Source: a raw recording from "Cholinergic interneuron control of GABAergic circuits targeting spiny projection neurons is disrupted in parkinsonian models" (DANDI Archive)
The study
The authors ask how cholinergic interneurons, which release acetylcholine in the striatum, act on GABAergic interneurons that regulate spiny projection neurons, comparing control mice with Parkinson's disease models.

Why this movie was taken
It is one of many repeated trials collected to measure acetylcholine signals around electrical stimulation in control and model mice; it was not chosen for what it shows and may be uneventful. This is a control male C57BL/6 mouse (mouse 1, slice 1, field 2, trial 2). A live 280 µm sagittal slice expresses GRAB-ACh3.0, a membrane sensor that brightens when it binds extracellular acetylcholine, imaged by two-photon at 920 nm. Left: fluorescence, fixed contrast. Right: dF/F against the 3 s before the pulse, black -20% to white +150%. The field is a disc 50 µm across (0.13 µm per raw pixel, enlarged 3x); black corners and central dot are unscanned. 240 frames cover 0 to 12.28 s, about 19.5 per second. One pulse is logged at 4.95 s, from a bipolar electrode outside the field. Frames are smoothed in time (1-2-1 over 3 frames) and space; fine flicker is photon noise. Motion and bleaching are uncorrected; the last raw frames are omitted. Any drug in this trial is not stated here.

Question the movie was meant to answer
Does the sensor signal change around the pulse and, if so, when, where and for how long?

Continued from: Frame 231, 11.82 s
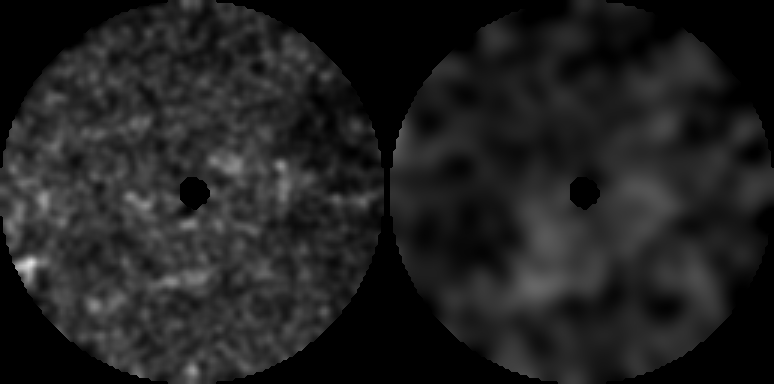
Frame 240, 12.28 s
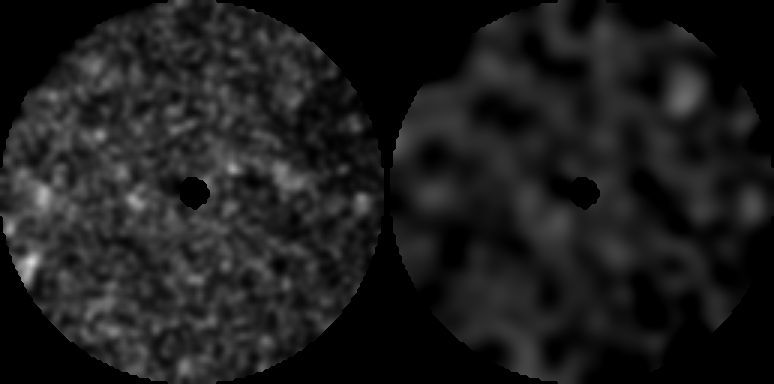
The neuropil settles back toward its resting acetylcholine signal after a small rise that now looks more like real release than noise. GRAB-ACh3.0 within 12 µm of the centre peaks at 11.87 s, about 15 percentage points above its level just before, or roughly a seventh of the evoked response. It then falls to about half within 100 ms and about a quarter within 250 ms. The evoked signal, timed from its own peak, kept about 60% after 100 ms and about a quarter after 300 ms, so the sensor's unbinding does not rule this event out. The rim gains only about 4 to 5 points, so a small, local volley from one or a few cholinergic interneurons is plausible. One event in one trial cannot settle it, and scattered noise patches are all that remain by 12.13 s.

A spot in the dim region reaches about 50 to 60% at 11.92 s, fades, and reappears nearby at 12.28 s without spreading, as scarce labelled membrane and few photons would allow.

Over the trial, the only certain event is therefore the pulse-evoked, field-wide release: it peaked within about 0.1 s and had largely cleared by 0.65 s, with no detectable synchronous rebound.

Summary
Striatal cholinergic axons branch so densely that transmitter from many release sites can reach the whole neuropil almost together. Until the pulse, this tissue showed only shifting, noise-like GRAB-ACh3.0 patches, after an early field-wide fade of about 10% that other control fields share and that is probably bleaching or another scan-onset effect. The pulse, logged at 4.95 s, probably fired many of these axons at once. The signal first rose at 4.88 s, early because of time smoothing and scanning, climbed steeply at 4.93 s, and peaked at 5.04 s at about 94% above reference on average (70 to 120% over most neuropil). The rim caught up within two frames, more likely through scan timing than diffusion, since other strongly responding control fields show the same order. The response then fell everywhere together, with a time constant near 0.24 s: half its peak by 5.21 s, under a quarter by 5.39 s and near rest by 6.11 s. Hydrolysis by acetylcholinesterase and sensor unbinding could both shape this decay. A smaller central rise at 11.82 to 11.87 s may have been spontaneous release; otherwise the neuropil stayed at rest until 12.28 s.

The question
Yes: the sensor signal changes around the pulse, and this movie answers clearly for this field and trial. Frames at 4.88 to 5.04 s show the rise, 5.09 to 5.60 s the decay, and 6.11 s the near-complete return. The response covers the whole 50 µm field. The dim region lags during the rise but reaches a similar fractional response by the peak. The signal lasts about 0.3 s above half of peak, and about 11% remains 0.65 s after the pulse. The movie answers only partly on exact onset, because smoothing spreads it over about one frame, and on release sites, which noise hides. It cannot give absolute acetylcholine, how long free transmitter lasted, or any difference from model mice.

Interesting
1. Acetylcholine's signal faded in centre and rim together, without a front. This could mean that release and clearance are both local throughout the neuropil. I am fairly sure of the uniform decay, less of its cause. In other striatal slices, inhibiting acetylcholinesterase lengthens the GRAB-ACh3.0 decay after one pulse (PMC13449880). Two other fields from this mouse decay more slowly, with time constants near 0.34 and 0.48 s, so sensor unbinding alone is unlikely to set the pace in every field, unless drugs or conditions differed. Comparing decay before and after partial enzyme block here would test it; a mutant sensor that cannot bind would exclude artefact.

2. Two processes at the outer edge of the dim region reached the 150% ceiling and stayed well above their neighbours until about 5.39 s. Their absolute gain in fluorescence is also among the largest in the field and the tissue did not shift measurably, so a low baseline or movement does not explain them. They could receive denser cholinergic input or carry sensor that responds better. Confidence is moderate that the excess is real, low on its cause. Averaging aligned trials and labelling cholinergic axons would help.

3. At 11.82 to 11.87 s the central signal rose about 15 percentage points, with 20 to 45% in a region about 20 µm across, then fell to about half within 100 ms, much as the evoked response fell from its own peak. The rise is about twice any other in the unstimulated parts of this trial, so small spontaneous release from one or a few interneurons is now likelier than noise. Confidence is low to moderate. Longer unstimulated recordings with tetrodotoxin, or paired recording from a cholinergic interneuron, would test it.

